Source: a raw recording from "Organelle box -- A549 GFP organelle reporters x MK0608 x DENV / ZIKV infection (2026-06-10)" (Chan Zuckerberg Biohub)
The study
Live A549 human lung adenocarcinoma cells carrying one GFP organelle marker and one mCherry virus reporter are imaged, uninfected or infected, with MK-0608 (a chemical inhibitor of viral genome replication) or its solvent DMSO.

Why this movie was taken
It is one of 16 fields of well D6, Zika virus with 30 uM MK-0608; comparison wells are Zika with DMSO and uninfected with either. Top left: GFP-G3BP1, a stress granule marker (maximum projection, perhaps not the cells' whole depth). Top right: label-free phase, one plane. Bottom left: mCherry pAL17, a ZIKV translocation sensor; from general knowledge, not the record, such sensors are anchored in the endoplasmic reticulum and move to the nucleus once cut by viral protease. Bottom right: merge, GFP green, mCherry magenta. Spinning-disk confocal, 0.352 µm per pixel. Four frames, at 0, 6, 12 and 18 h after the first; filming began a few hours after virus was added, dose not given. Cells can move, divide or detach unseen between frames. Gamma 0.7, fixed contrast, bright parts can saturate; no bleaching, drift or focus correction. Fields of a well may overlap and are not independent replicates.

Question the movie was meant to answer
In Zika-exposed cells given MK-0608, do the distributions of G3BP1 and the sensor, or the cells' appearance, change over 18 h, and in which cells?

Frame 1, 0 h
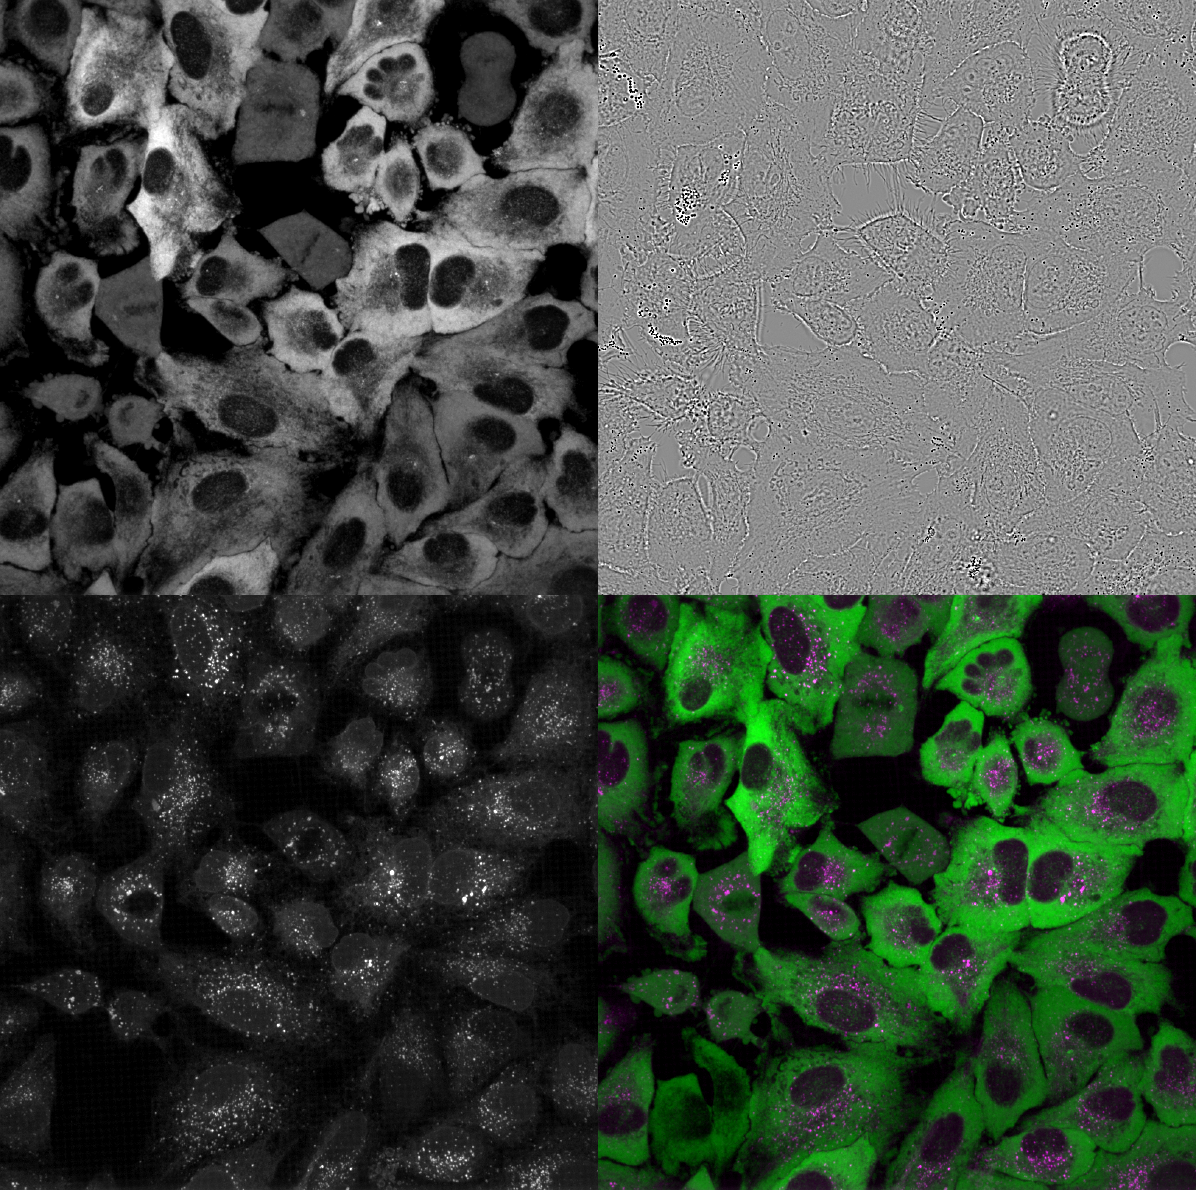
These A549 lung epithelial cells carry two reporters for different consequences of Zika infection. G3BP1 is an RNA-binding protein normally spread through the cytoplasm; when stress stalls translation, it condenses with untranslated mRNA into stress granules. The sensor is thought to sit in the ER membrane until the viral protease frees its mCherry to enter the nucleus. Since MK-0608 blocks genome replication, effective inhibition should leave little protease, so the sensor should stay out of nuclei.

At this start, hours after virus addition, the cells look largely unstressed: G3BP1 fills the cytoplasm and is mostly excluded from interphase nuclei, with only a few small bright specks and no clear stress granules. Cells are still cycling. Three hold a metaphase-like chromosome band, with G3BP1 spread around it now that no nuclear envelope excludes it, one dumbbell-shaped cell is dividing in two, and two small blebbing neighbours with compact dark chromatin are probably just-separated daughters. One nucleus is deeply multilobed, and several others are already notched, kidney-shaped or two-lobed.

The sensor forms perinuclear puncta, probably mCherry accumulated in lysosomes, over a faint haze that in many cells is netlike and outlines the nuclear envelope, as an ER-anchored protein should. Many nuclei already show weak signal, which could be baseline leakage, out-of-focus ER or early cleavage, so only a later rise would be informative. A couple of cells at the lower left show almost no sensor and could not report infection. Which cells are infected cannot yet be told.

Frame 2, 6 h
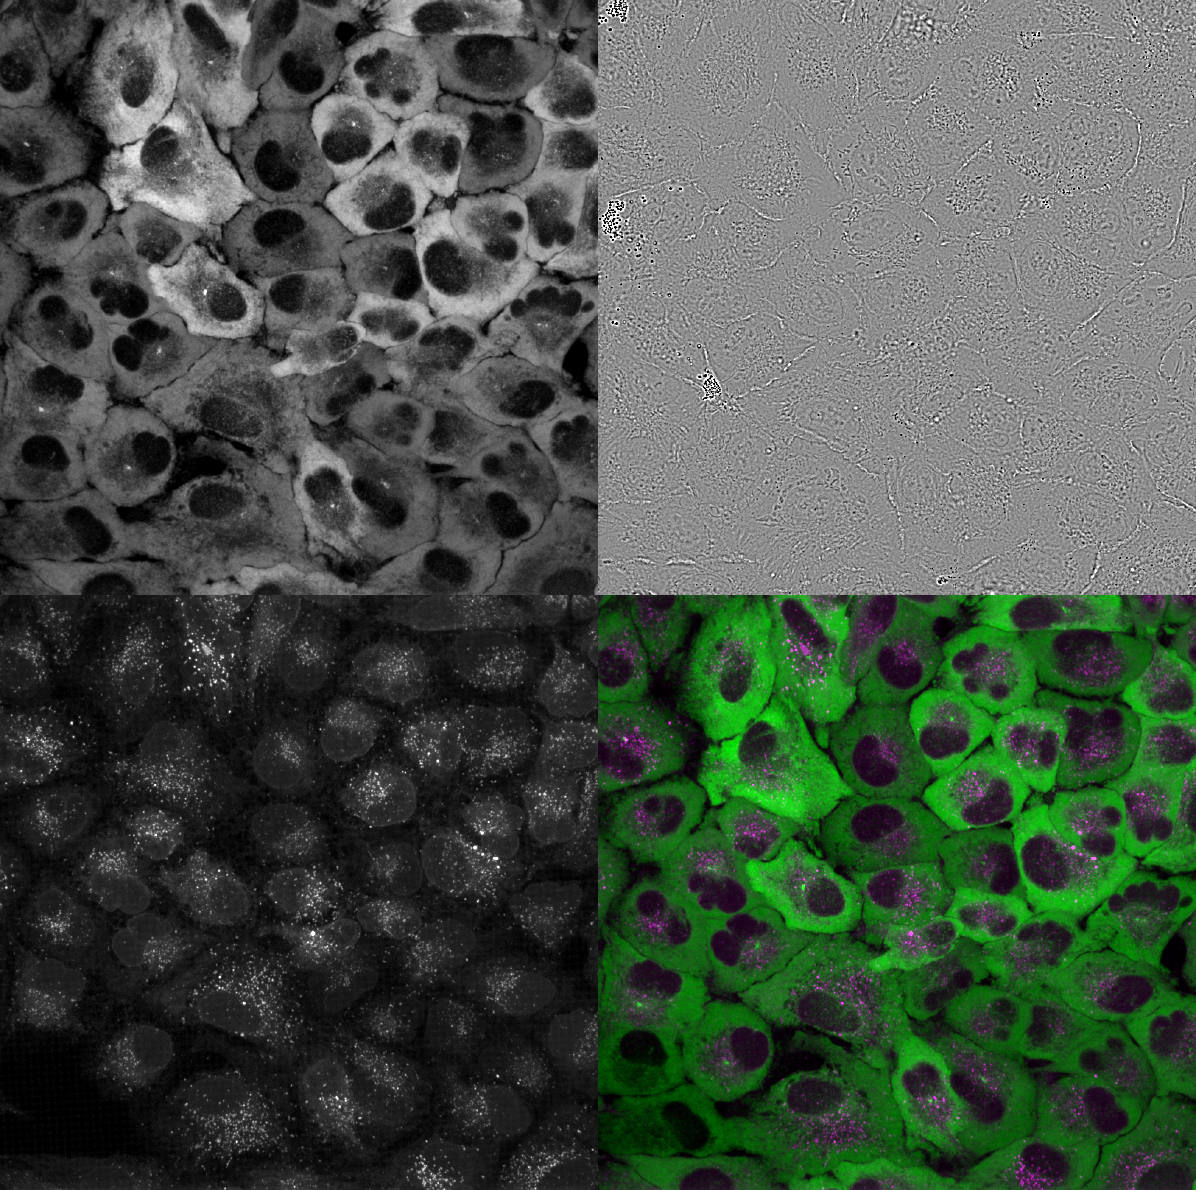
The cells close their sheet over these six hours, spreading and probably also dividing into the gaps until most touch neighbours, with no visible wave of death. No clear metaphase band or dividing cell remains, so the earlier mitoses have ended, though the wide interval hides how.

Many more nuclei are now lobed or kidney-shaped, often curving around a cluster of sensor puncta. Mitotic errors or exit without proper division could produce this, as could crowded perinuclear organelles. In A549 cells, Zika replication vesicles can also gather on one side of the nucleus, at the centrosome (PMC13288479). Yet uninfected cells in neighbouring wells, with or without MK-0608, carry lobed nuclei too, so the shape alone identifies neither infection nor a drug effect.

G3BP1 remains diffuse in the cytoplasm; several cells have a single juxtanuclear speck, unlike the scattered granules of a typical stress response, and uninfected cells show the same speck. Sensor puncta persist, the nuclear envelope is still outlined, and nuclear haze shows no convincing rise. Most of the sensor therefore still appears anchored. That fits suppressed protease production, but equally uninfected cells or too early a time.

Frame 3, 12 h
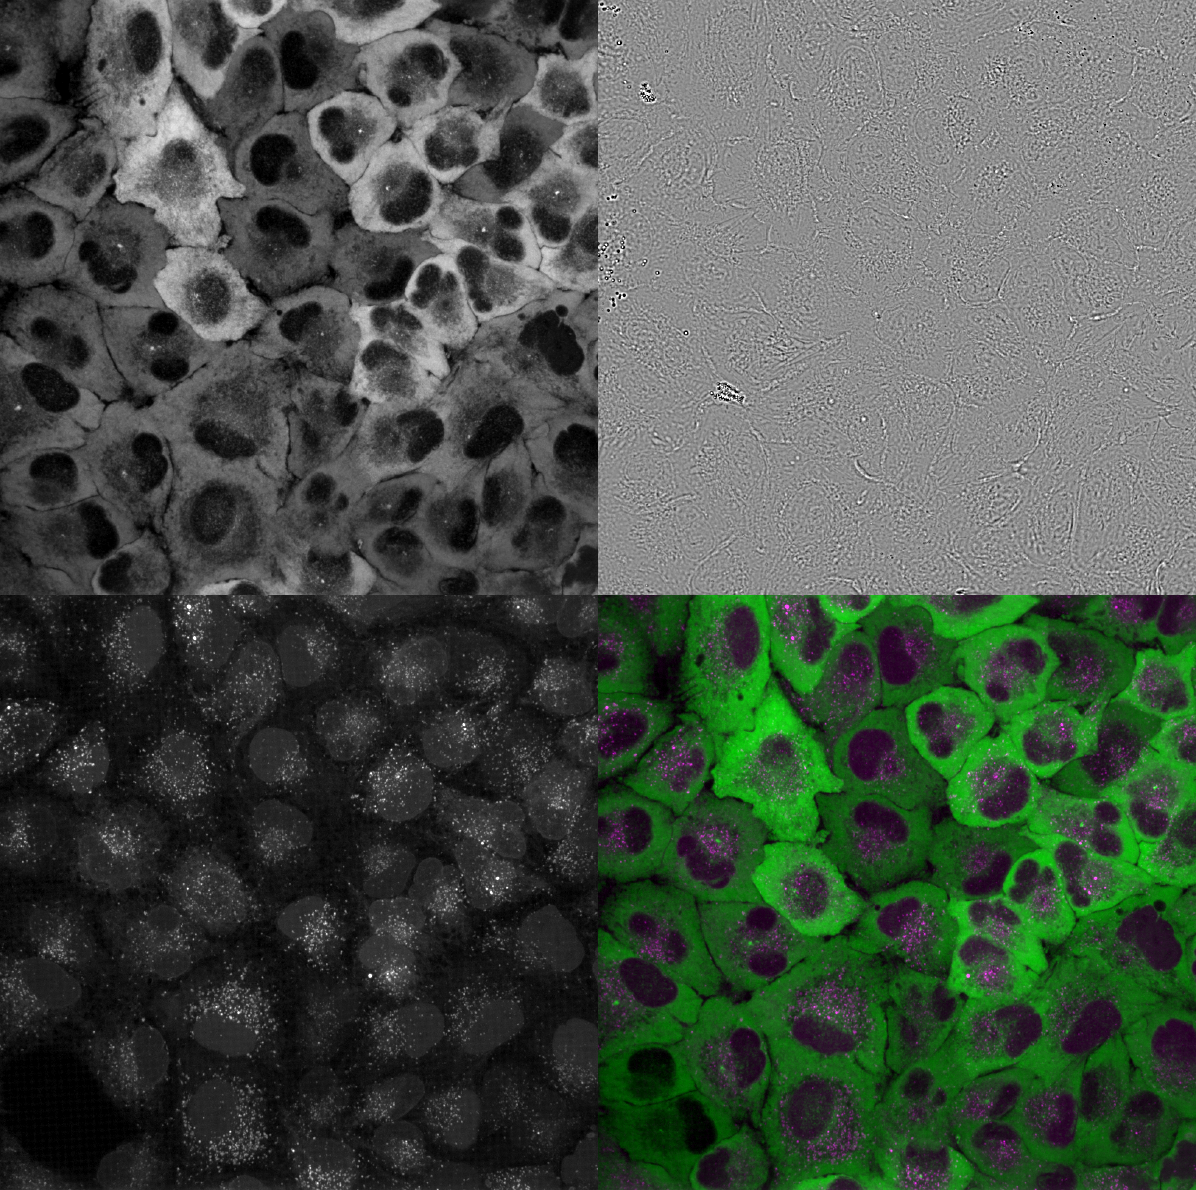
The sensor now fills many nuclei with smooth, even signal that stands out from the surrounding cytoplasm more clearly than at 6 h, the first hint of nuclear accumulation. The nearly sensor-free cells at the lower left stay dark, so general background does not explain it. The median nuclear excess over nearby cytoplasm is roughly 1.4 times that at 6 h. Protease from incoming genomes, or replication escaping MK-0608, could release mCherry, but so could slow basal leakage or a focus shift. One uninfected, drug-treated field shows a small rise at this time too, so this step alone is weak evidence. Puncta remain prominent, and the rise does not identify infected cells.

G3BP1 still forms no scattered stress granules. In many cells one speck sits in the nuclear hollow, where the centrosome often lies, so it may be a centrosome-associated deposit; uninfected cells have it as well. Beside many of the indented nuclei, G3BP1 is thinned and grainy among the sensor puncta, probably because organelles displace it. This fits crowding or ER remodelling as the source of some nuclear indentation, though separate lobes and small satellite nuclei still suggest mitotic errors. The sheet remains intact, without obvious mitosis or widespread death.

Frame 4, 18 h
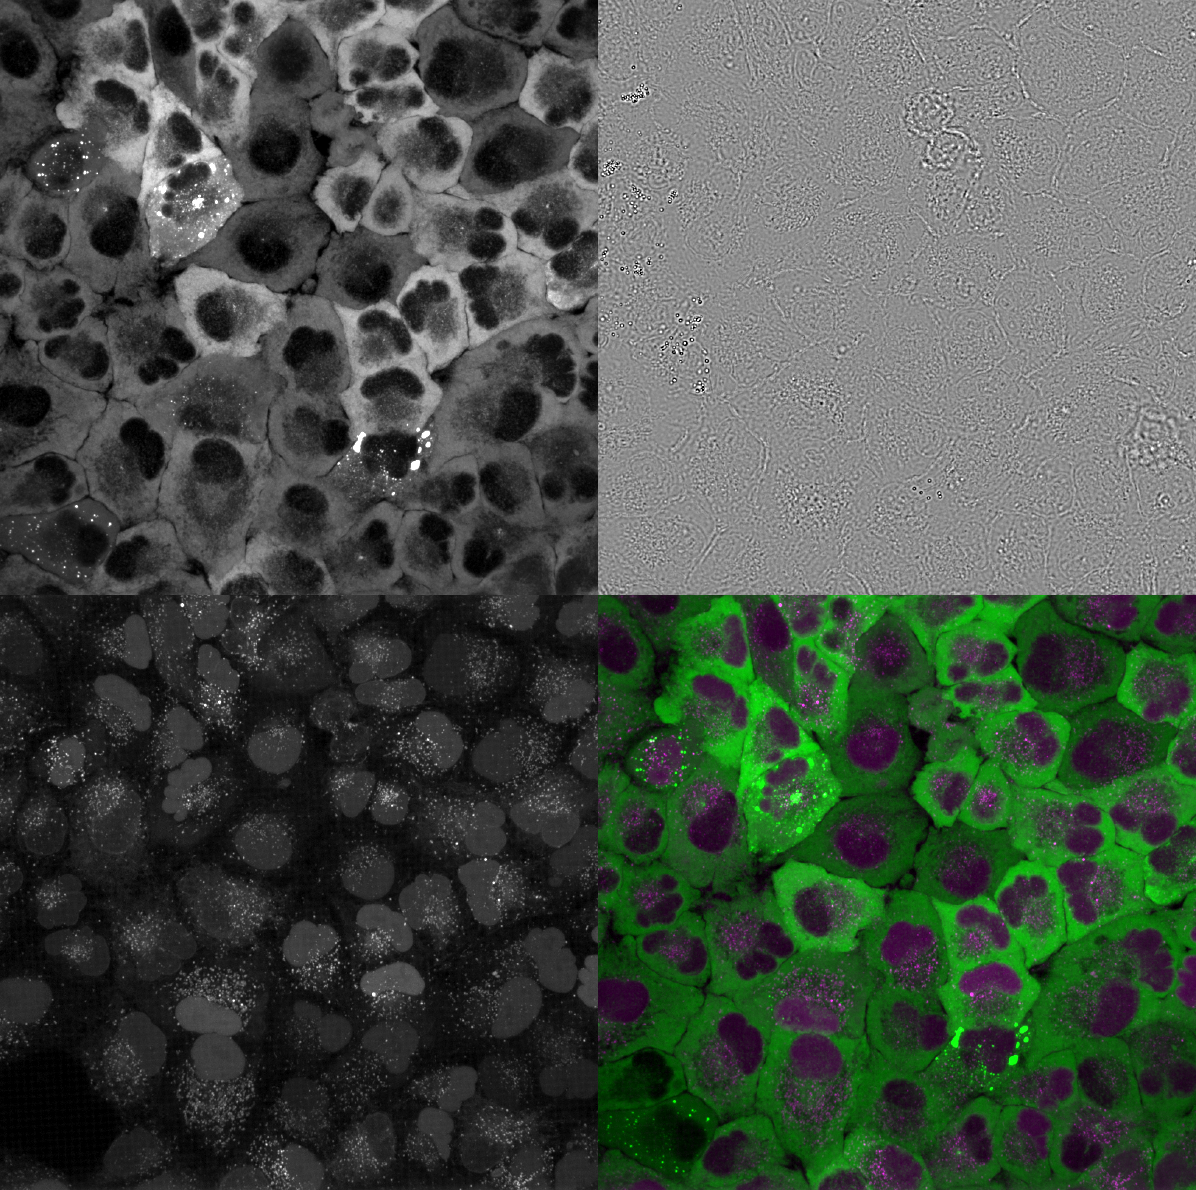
A minority of cells now assemble G3BP1 into many cytoplasmic foci, the first stress-granule-like response here. Five of several dozen clearly do so, and a sixth at the field edge may. Some hold scattered small granules, one brightly expressing cell has dozens around a large juxtanuclear cluster, and another bears large, saturated bodies flanking its nucleus, perhaps fused granules or aggregates. PKR sensing viral double-stranded RNA could stall translation this way, although Zika can also suppress granules (PMC6613768). None of the three uninfected fields examined, two with MK-0608 and one with DMSO, forms such foci by this time, so drug, crowding or G3BP1 overexpression alone is an unlikely cause.

The sensor now fills most nuclei smoothly, though unevenly, while its netlike cytoplasmic haze and nuclear rims fade. This looks like relocation from the ER, as expected if protease is releasing mCherry, rather than brighter expression. Uninfected cells keep their haze. The two responses only partly coincide: one finely granular cell has a bright nucleus, its somewhat dimmer neighbour has no granules, the brightest nucleus measured has none, and the cell with the largest bodies has a dim nucleus. One granular cell lacks sensor and cannot report. Some viral protein production probably escapes MK-0608.

Many nuclei are deeply lobed. Two clusters of blebbed, refractile material suggest isolated dying cells, while the sheet persists.

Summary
These A549 cells report two possible consequences of Zika infection: G3BP1 condensing with stalled mRNA, and viral protease freeing mCherry to enter the nucleus. MK-0608 should limit both by blocking genome replication.

At 0 h, G3BP1 was diffuse without clear stress granules, several cells were in mitosis, and sensor haze outlined the ER and nuclear envelope. By 6 h the cells had closed most gaps, those mitoses had ended, and more nuclei were lobed or kidney-shaped around sensor puncta. At 12 h sensor stood out modestly in many nuclei. By 18 h it filled most of them, strongly in some, while cytoplasmic haze faded; about five cells of several dozen held multiple G3BP1 foci, from fine granules to large bodies. Two clusters of blebbed material suggested isolated death, but the sheet survived.

The likeliest reading is delayed, incompletely blocked infection. A second field of this well behaved similarly, and three uninfected fields showed neither change. In one Zika field with DMSO, granules began by 6 h and many cells had them by 12 h, with brighter nuclei. In Vero cells this nucleoside (7DMA) halved virus yield near 10 µM (PMC4862633), so 30 µM need not block every cell.

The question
Yes, the distributions change. Nuclear sensor rises in many cells (12 and 18 h), with median excess over nearby cytoplasm about 3.5 times its starting value by 18 h; in the uninfected fields it stays low. G3BP1 forms multiple foci in only about five cells (18 h). The two changes overlap incompletely: the brightest nucleus measured belongs to a cell without granules, the cell with the largest bodies has a dim nucleus, and one granular cell barely expresses sensor. Nuclear lobing spreads from 6 h onward, but lobed nuclei are also common in uninfected wells.

Compared with DMSO, the response is later and weaker, consistent with a working but partial block. That rests on two fields of one drug-treated infected well against one field with DMSO. The movie does not prove which cells are infected, and six-hour gaps prevent reliable tracking of individual cells.

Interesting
1. Nuclei become lobed around organelle clusters, with some separate lobes. Indentation by organelles or ER, or failed mitosis, could do this. The increase in this field is clear, but uninfected DMSO cells also show much lobing, so a drug effect is not supported and a viral contribution is uncertain. Test with a DNA label, lamin and viral double-stranded RNA staining, and frequent imaging in all four conditions.

2. At 0 h, cells with metaphase bands and the dividing cell have dimmer G3BP1 than most interphase neighbours. Some rounded cells in uninfected wells are dim too, so infection is not needed. Mitotic swelling, altered protein turnover or cell geometry could contribute. Test by following single cells through mitosis with z-stacks and a free fluorescent volume marker.

3. At 18 h, some of the brightest sensor nuclei lie in adjacent cells. They could be sisters sharing infection or sensor level, or a local spread focus. Confidence is low, as only a few pairs exist. Test with lineage tracking, viral antigen staining and neighbour statistics across independent wells.

